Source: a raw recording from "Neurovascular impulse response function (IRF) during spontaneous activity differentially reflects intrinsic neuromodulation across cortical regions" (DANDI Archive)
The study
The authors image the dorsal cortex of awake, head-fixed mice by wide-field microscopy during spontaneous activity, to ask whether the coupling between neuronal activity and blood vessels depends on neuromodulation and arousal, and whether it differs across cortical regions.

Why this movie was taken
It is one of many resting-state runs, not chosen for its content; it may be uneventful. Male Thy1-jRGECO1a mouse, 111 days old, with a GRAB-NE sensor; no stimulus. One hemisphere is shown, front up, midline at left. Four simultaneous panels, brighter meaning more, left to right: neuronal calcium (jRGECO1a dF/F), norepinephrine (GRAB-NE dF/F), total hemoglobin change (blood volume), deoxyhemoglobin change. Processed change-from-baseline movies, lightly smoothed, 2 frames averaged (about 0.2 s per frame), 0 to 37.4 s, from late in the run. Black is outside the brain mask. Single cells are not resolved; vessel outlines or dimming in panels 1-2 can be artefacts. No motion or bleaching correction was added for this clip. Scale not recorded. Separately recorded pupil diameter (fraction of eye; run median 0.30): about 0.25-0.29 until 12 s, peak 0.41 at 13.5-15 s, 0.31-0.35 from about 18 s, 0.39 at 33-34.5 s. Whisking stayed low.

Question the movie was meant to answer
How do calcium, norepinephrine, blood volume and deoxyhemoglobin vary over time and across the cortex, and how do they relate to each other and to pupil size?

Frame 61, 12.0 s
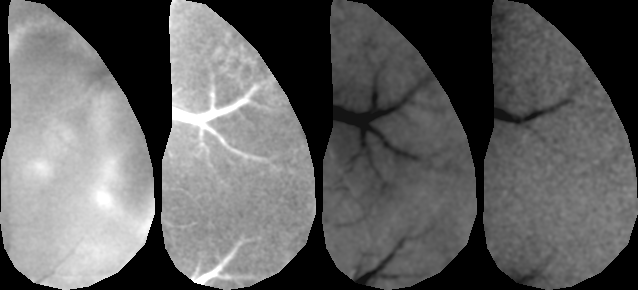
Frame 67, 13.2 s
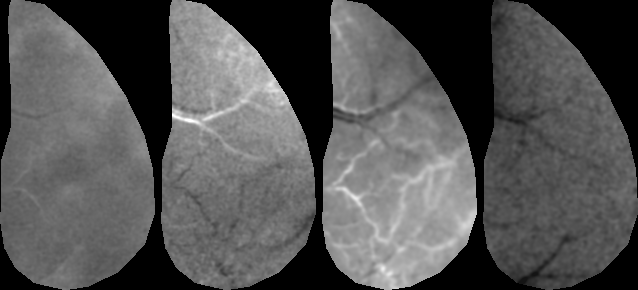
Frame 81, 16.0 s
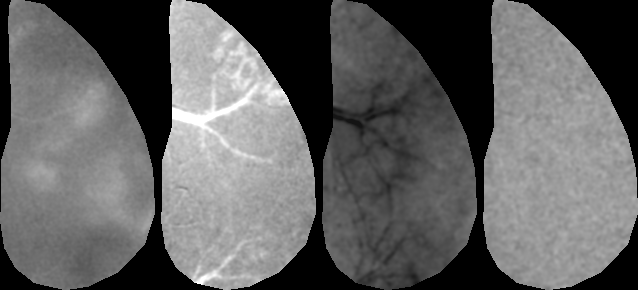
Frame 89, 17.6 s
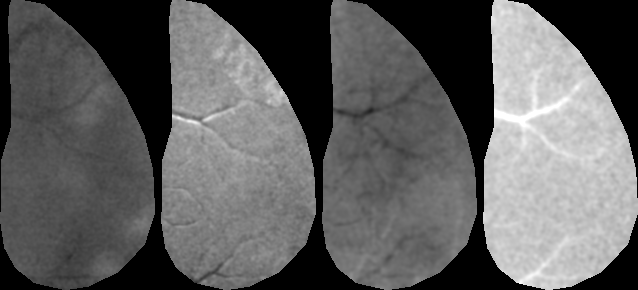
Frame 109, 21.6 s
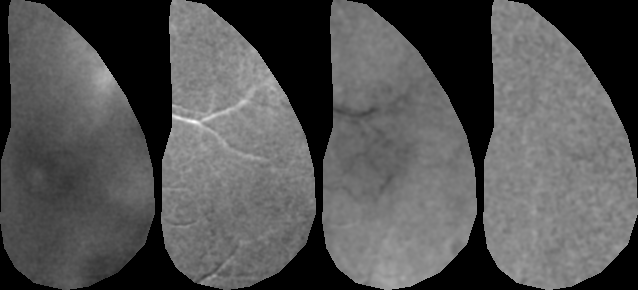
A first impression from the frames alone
A second broad calcium wave 1.8 s after the first brings no added dilation and is followed by a volume trough. Frames: calcium is again high almost everywhere at 13.8 s, about two-thirds of the first peak. The arterial network is already fading by 14.8 s, and volume is very low by 16.0 s while GRAB-NE is high. Summed linear responses would predict prolonged hyperemia. Inference: a refractory or saturating vascular response, active constriction with a slower onset than dilation, or a fall in systemic pressure. This is a test within one arousal, separate from comparing the two arousals.

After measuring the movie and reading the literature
Second brain-activity wave adds no clear blood volume
In one event in one awake mouse, blood volume stopped rising and fell back to its resting range during a second brain-wide burst of neuronal activity, but a held-out test could not show that the vessels failed to respond to that second burst; only a shortfall about two seconds later stands out, and its cause is untested.

Neuronal activity normally widens cortical arteries within about a second. The first reader saw two broad calcium waves 1.8 s apart in one arousal and proposed that vessels were refractory, saturated, constricted or starved of pressure during the second.

The deciding test came out against a lost second response. I set the calcium-to-volume gain on the first wave alone and predicted what should follow. At 14-15.4 s, when the second wave's response was due, the shortfall was within ordinary fluctuation in all five regions. Tests needing many pairs, breathing, blood pressure or blocked norepinephrine cannot be run. This is 1 event, in 1 of 6 movies.

What is seen: calcium reached 4.30% at 12.0 s and 2.94% at 13.8 s, while arterial volume peaked at 13.2 s and was near zero by 14.8 s. Clipping and motion do not explain this. The "trough" is within resting range: 25th percentile of quiet frames in central tissue, 12th over the hemisphere. It began with a one-frame, vein-weighted drop at a third, smaller calcium burst. Similar drops follow calcium jumps significantly in 2 of 6 movies, so a breath, pressure change or cross-talk is possible.

The better reading is low coupling throughout the arousal. A kernel from the later arousal overpredicts already at 12-13 s by 1.49 uM, and a kernel fitted to this event reproduces the early fade. This has its own difficulty: at 15.6-17.4 s the held-out prediction is too high by 0.79-1.85 uM in central tissue, lower than all 50 overlapping null segments, though these hold only about 3 independent stretches. A delayed constriction or a systemic event could add this. Separate gains per wave also suggested a weaker second response with borrowed kernels, but not clearly with the event's own. A fixed volume ceiling is excluded.

Cause is untested. Norepinephrine signal stayed raised in this arousal after hemoglobin was regressed out. Yet over 5 bursts in 2 mice the link with gain is not significant (p 0.10), the fitted term changes sign, and hemoglobin leads the sensor in quiet periods.

In other movies, of 3 bursts with calcium held as high late as early, volume failed to grow in 2 and grew in 1.

Frame averaging cannot create the fade; the short excerpt and clipped display do limit the comparison of arousals. The source's abstract already reports failure of the impulse response at high norepinephrine; its paper was not available. A review reports shorter hyperemia in norepinephrine-enhanced animals. What is left is one example, with a late shortfall worth testing in full runs.

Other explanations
1) Refractoriness specific to wave 2. For: with borrowed kernels gain is 0.44 for wave 1 and -0.06 for wave 2 in parenchyma (p 0.06), 0.84 and -0.18 in arteries (p 0.00, 1000 resamples). Against: with the event's own kernel p 0.14 and 0.11; anterior p 0.13-0.50; held-out residual at 14-15.4 s within the null. A fixed volume ceiling is excluded: the same arteries later reach at least 6 uM, the display maximum, with 49% of arterial pixels clipped. About 10%. 2) Slow or delayed constriction, or an undershoot. For: the late shortfall at 15.6-17.4 s; an undershoot term raises the 8-19 s fit from R2 0.59 to 0.72. Against: HbT stays in the resting range and the final fall is a single-frame step, too fast for constriction alone (inference). About 25% as a contributor. 3) Fast systemic event (breath, pressure, venous emptying). For: all mask pixels fall in both steps, veins about twice as much; the five largest vein falls coincide with calcium jumps, p<0.001 in the main movie and in other5. Against: not significant in 4 of the 6 movies (p 0.10-0.84), the test was chosen after seeing the steps, and optical cross-talk is not excluded. About 40% as a contributor to the step at 15.6 s; 10% as whole cause. 4) Falling phase of the ongoing hemoglobin oscillation: quiet HbT spans -2.06 to 0.02 uM, and falls as large as the early fade are not rare in parenchyma. About 20% for the early fade. 5) Motion or clipping as the source of the fade: excluded by checks.

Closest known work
Nearest opened: the dataset 001211 record, same kind of mice and the same IRF failure at high NE, stated across runs; what is left as new is only one described pair of waves. PMC12516802 (review, opened in passages): NE constricts arterioles and capillaries; NE-enhanced animals have short, localized hyperemia and NE-deficient animals prolonged hyperemia, citing Bekar 2012; evoked, not spontaneous. PMC3519408 (Bekar 2012): tried, not in the open collection. PMC4922613 (opened in passages): global hemodynamic fluctuations follow pupil in awake mice, noradrenergic cause suggested; no calcium or NE. PMC12604857 (opened in passages): post-stimulus volume undershoot at 2-4 s, lost after type-I nNOS neuron ablation; its delay resembles the late shortfall here, but single evoked stimuli. PMC8802326 (opened in passages): respiration and body signals confound awake hemodynamics. PMC11177117 (opened in passages): similar two-fluorescence, two-reflectance system, 3-9% jRGECO1a cross-talk into the green fluorescence. One search for paired-stimulus refractoriness returned nothing on paired spontaneous waves; one search is not proof of absence.

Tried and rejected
Unconstrained lag regression: trained on 0-31 s it leaves 0.06 and 0.04 uM at 14-15.4 and 15.6-17.4 s in parenchyma, but this is in-sample and its kernels oscillate. The full-clip version leaves -1.32 and -0.85. The quiet-only version gives the opposite sign (+1.71 at 14-15.4 s) and also misses 33-36 s by +4.31, so it is not trusted, but it does go against the claim. Borrowing kernels from other movies: free-fit R2 0.03-0.14 in four of five, sometimes with negative gain. NE as a causal regressor: unstable. My earlier draft said three other movies show sustained calcium without growing volume; the event count in a check narrows this. Seventh event window dropped for lack of a calcium rise. Motion test failed in a check, redone in a check. Pupil supplied only as 1.5-s means, too coarse to separate waves. Raw-data processing: pairs of frames are averaged (0.2 s), which cannot make waves 1.8 s apart or a fade over 1.6 s, and a further halving of the rate keeps the same shape. The clip is 37.4 s near the end of a 6000-frame run, chosen from its more variable-pupil half, so the long-term baseline and run-average kernel are missing and the "low gain" rests on comparison with one other arousal. Clipping at display white affects that comparison: 3.7% of calcium pixels at 32.6-33.8 s and 49% of arterial HbT pixels at 33.6-35.4 s.

